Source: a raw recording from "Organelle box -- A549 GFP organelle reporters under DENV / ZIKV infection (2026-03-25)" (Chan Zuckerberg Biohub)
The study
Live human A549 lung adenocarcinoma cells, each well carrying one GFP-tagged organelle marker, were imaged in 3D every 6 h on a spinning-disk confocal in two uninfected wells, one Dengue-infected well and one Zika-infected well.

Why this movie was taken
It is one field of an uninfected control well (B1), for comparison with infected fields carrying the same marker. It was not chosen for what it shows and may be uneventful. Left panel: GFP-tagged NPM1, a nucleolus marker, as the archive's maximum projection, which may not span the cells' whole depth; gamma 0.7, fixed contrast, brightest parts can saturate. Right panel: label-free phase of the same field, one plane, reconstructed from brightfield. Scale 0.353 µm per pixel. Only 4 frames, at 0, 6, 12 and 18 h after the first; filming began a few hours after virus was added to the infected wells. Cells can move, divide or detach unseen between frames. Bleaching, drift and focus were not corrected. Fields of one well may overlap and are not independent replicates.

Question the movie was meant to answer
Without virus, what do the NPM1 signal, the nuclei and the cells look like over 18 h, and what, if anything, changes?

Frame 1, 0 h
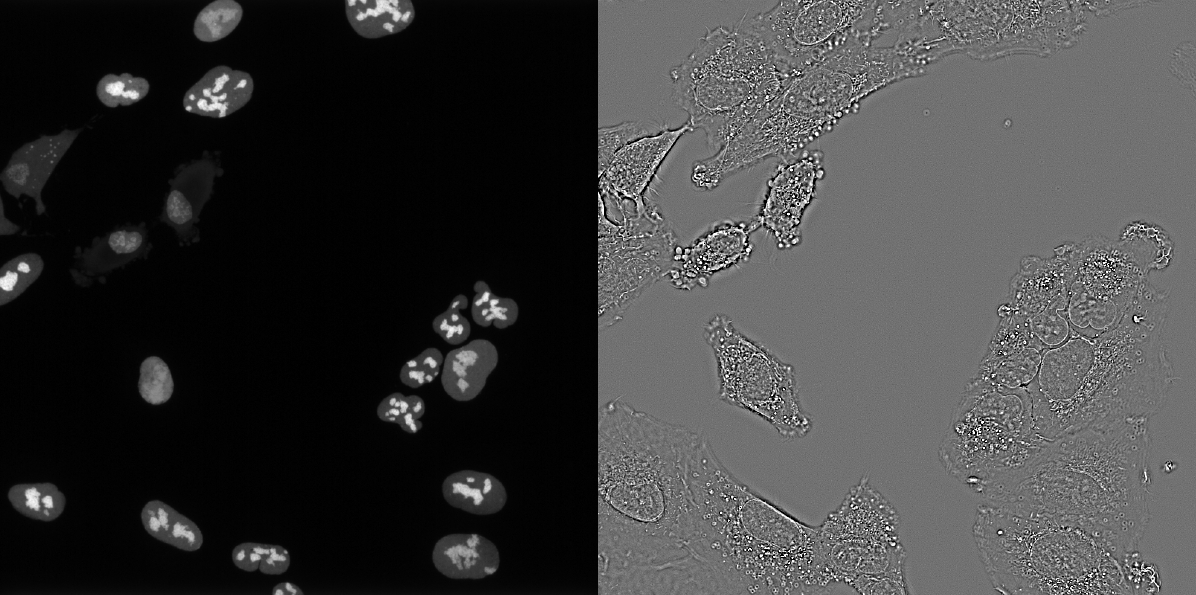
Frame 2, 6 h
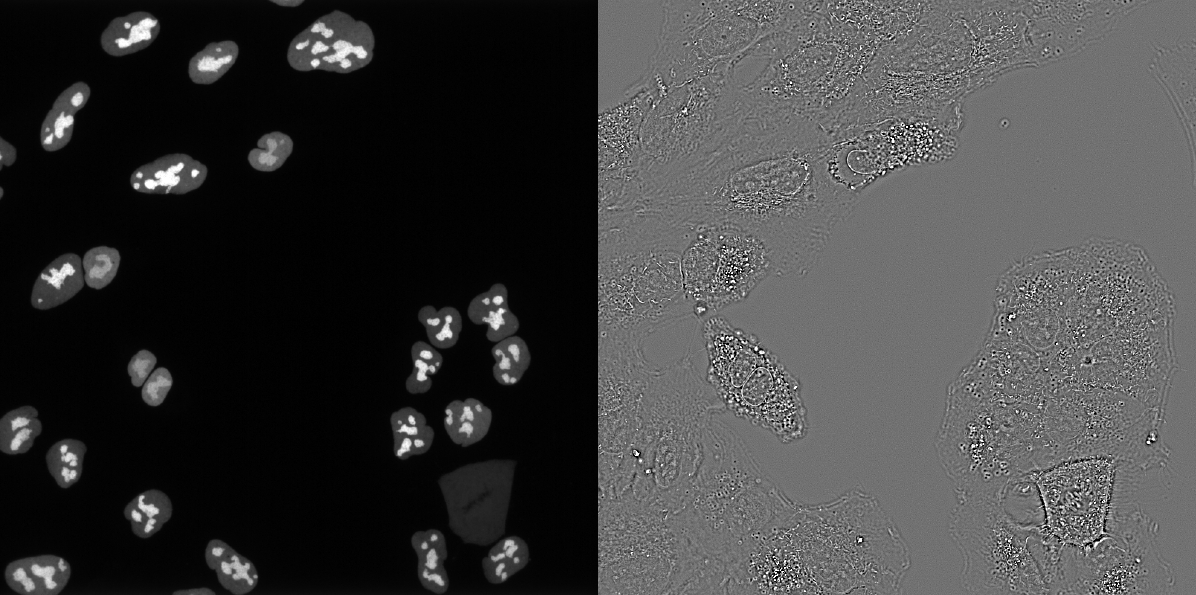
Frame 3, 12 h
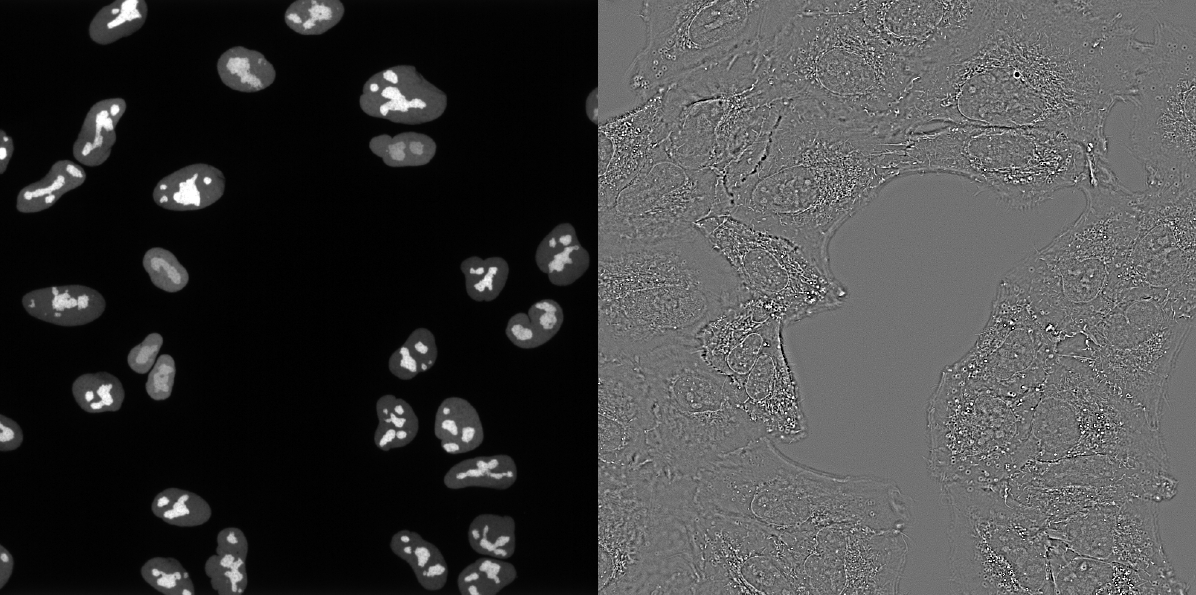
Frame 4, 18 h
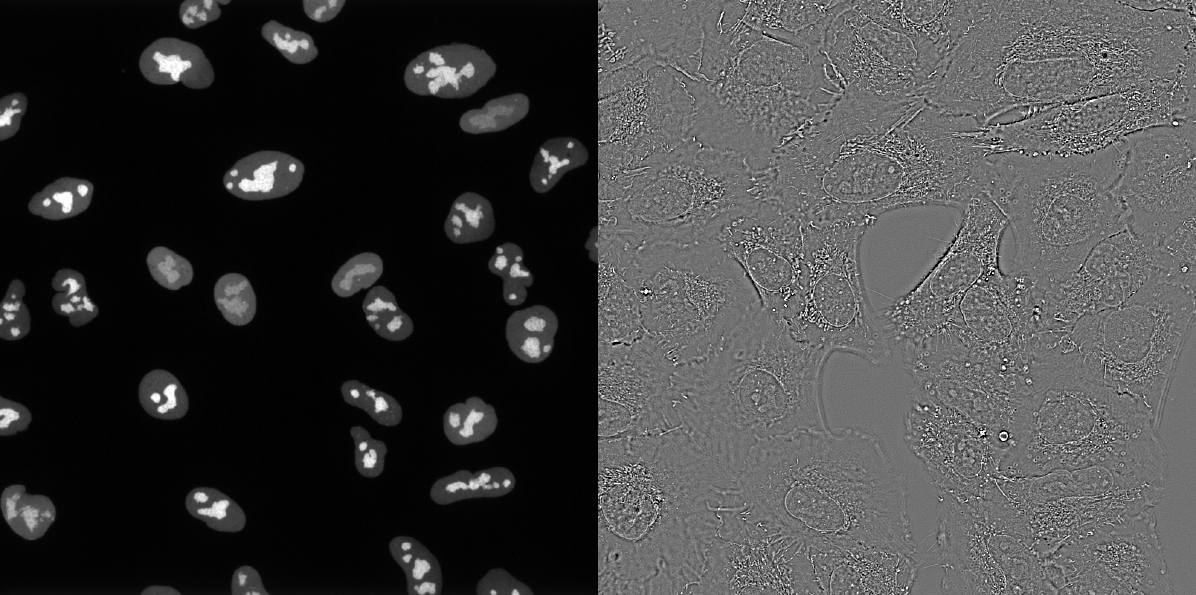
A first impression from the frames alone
Lasting low-contrast nucleolar state with a bright nucleoplasm in a minority of neighbouring cells. Seen: four nuclei at 6, 12 and 18 h have pale but spatially assembled nucleoli. Their nucleoplasm is as bright as or brighter than that of typical nuclei, while close neighbours stay bright. The constant count does not prove that they are the same cells. Known: NPM1 exchanges between the granular component and the nucleoplasm. Inference: a weaker nucleolar preference that lasts far longer than normal post-mitotic rebuilding. It could come from a shared mitotic history, lower rRNA output, altered NPM1 modification, or a different ratio of tagged to untagged protein. As the nucleoplasm is not dim, low tag expression alone is a poor explanation.

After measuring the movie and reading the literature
Two kinds of NPM1-reporter nuclei in one culture
In six movies of these cells, about one nucleus in eight held the tagged protein NPM1 only weakly in its nucleolus, with very few intermediate nuclei, and no nucleus that could be securely followed for 6 h changed class; why the two classes exist, for example a faulty tag or a lasting cell state, was not tested.

What could not be tested comes first: no genotype, endogenous NPM1, 3D stack or filmed division of a pale cell is available, so neither cause nor inheritance is shown.

NPM1 normally concentrates in the granular part of the nucleolus. The first reader saw four nuclei in which it does so weakly while the nucleoplasm is bright. That holds. With display gamma undone, 12 pale nucleus-frames at 6-18 h have nucleolus-to-nucleoplasm ratios of 1.73-2.21, whereas the 53 others passing the filter lie at 3.34-7.18; some edge-cut nuclei fall between. Pale nucleoli are dimmer and their nucleoplasm brighter, with overlapping totals, so redistribution is the main difference.

Across six movies the pale nuclei look like a class rather than a tail. In single snapshots, 11 of 81, 11 of 98, 11 of 101 and 18 of 123 nuclei fall below 2.3, and only 0-3 lie between 2.3 and 3.25 (0-4 without filtering). About five of 51 pale detections are doubtful objects. The classes survive black-point shifts, though absolute ratios change, and a maximum projection cannot give true partition coefficients. Edge sharpness is nearly equal. Clear pale nuclei occur in the main movie and 3 of 5 others: uninfected, dengue (from the first frame) and Zika. One field of the same uninfected well has none.

The state lasts at least 6 h: 7 of 7 secure pale links stay pale, two uninfected and five dengue, and 87 typical links stay typical; the three apparent crossings join mismatched objects. Only a dengue-field pair is recognisable for 18 h. Its ratio declines slightly, so the low ratio is not strictly fixed. Post-mitotic rebuilding alone fits poorly: just-divided nuclei also have ratios near 1.8, but with cytoplasmic GFP and speckles, and six hours later that field is all typical.

My best guess, about 50%, is a reporter subpopulation whose tagged NPM1 is poorly retained. Tagged NPM1 isoforms lacking C-terminal or basic segments look similar, and tagged populations can carry imperfect alleles. Nucleoli remain visible in label-free phase of pale nuclei, but with lower contrast, and in one uninfected field the test was not convincing (2 of 5), so a truly altered nucleolus, about 33%, remains possible; stress releases NPM1. Clustering expected of clones appeared in only 2 of 7 tests.

The record has no paper and no construct details. Nearest known is PMC3902904; what is left as new is the spontaneous coexistence of two classes in one culture. Anyone scoring viral effects on NPM1 here should separate the classes first: 6 of 12 complete nuclei in one dengue field were pale at the first frame.

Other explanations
1) Stable endogenous cell state: altered NPM1 modification, chronic nucleolar stress or lower rRNA output (about 0.33). For: stress releases NPM1; main-movie pale cells are compact, granular, gap-edge cells; slightly weaker phase nucleoli; ratio drifts in the dengue pair. Against: few intermediates; viable, motile cells; nucleoli large and irregular rather than rounded or capped; pale nuclei in dengue include very large, stationary ones. EU, FRAP or a second marker not available. 
2) Slow post-mitotic rebuilding as the whole account (about 0.04). For: just-divided nuclei have ratio 1.78 and 1.83 in B1 field 0 at 6 h. Against: those have high cytoplasmic GFP and speckles; all 16 filtered nuclei in that field 6 h later are typical, including a bright abutting pair (not securely linked); 7 pale links last at least 6 h. 
3) Tag level alone (about 0.08). For: brighter nucleoplasm. Against: totals overlap (main pale 178-433, typical median 425) and nucleoli are dimmer. Untagged NPM1 is not seen. 
4) Projection, thickness or focus (about 0.05). For: maximum projection, no stacks; main pale nuclei are in taller cells; absolute ratios depend on black point. Against: edges almost as sharp (0.252 vs 0.268), both classes side by side, pale nuclei from about 700 to 3,100 px.

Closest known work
Nearest: PMC3902904 (opened, passages): in HeLa, EGFP-Flag-tagged B23.1 is mainly nucleolar, B23.2 in nucleoplasm and nucleolus, B23.3 mainly nucleolar but clearly nucleoplasmic, both exchanging faster. Same: weak retention of tagged NPM1 with nucleoli still marked. Differs: deliberate transient expression. Left as new: two spontaneous classes within one reporter culture, few intermediates, no verified switch in 6 h. 
PMC5707013 (opened, passages): eGFP-NPM1 R2 is nucleoplasmic, the AML mutant cytoplasmic; transfected cells. 
PMC5133708 (opened, passages): Cys275 oxidation moves NPM1 to nucleoplasm; imposed acute stress. 
PMC3595268 (opened, passages): UV shifts NPM and its nucleolar/nucleoplasmic ratio; damage response. 
PMC11037917 (opened, passages): tagged populations carry diverse alleles including indels and mutated tags; not NPM1. 
PMC5838202 (opened, passages): nucleoplasmic and nucleolar NPM1 oligomer pools; population biochemistry. 
PMC6265330, PMC5827731, PMC4786410, PMC13663732: seen in search, not opened. Ten keyword searches in open literature cannot prove absence.

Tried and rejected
Rejected: defocus, saturation, display gamma and black-point shift as the source of the two classes; infection as the cause; low total NPM1 alone; post-mitotic rebuilding alone. My own claims withdrawn on checking: 13 pale links (swapped pair partners; now 7 secure), a secure 18 h track of one uninfected nucleus (only its 0-6 and 12-18 h links are secure; 6-12 h is inferred), a near-empty gap in every nucleus (0-4 intermediates per snapshot), a fixed partition ratio (it drifts in the dengue pair), and clonal clustering as firm evidence (2 of 7 tests). Unsettled: whether the isolated cell divided between 0 and 6 h or held two overlapped nuclei (area 1338 -> 723+866), so inheritance through division is not shown.

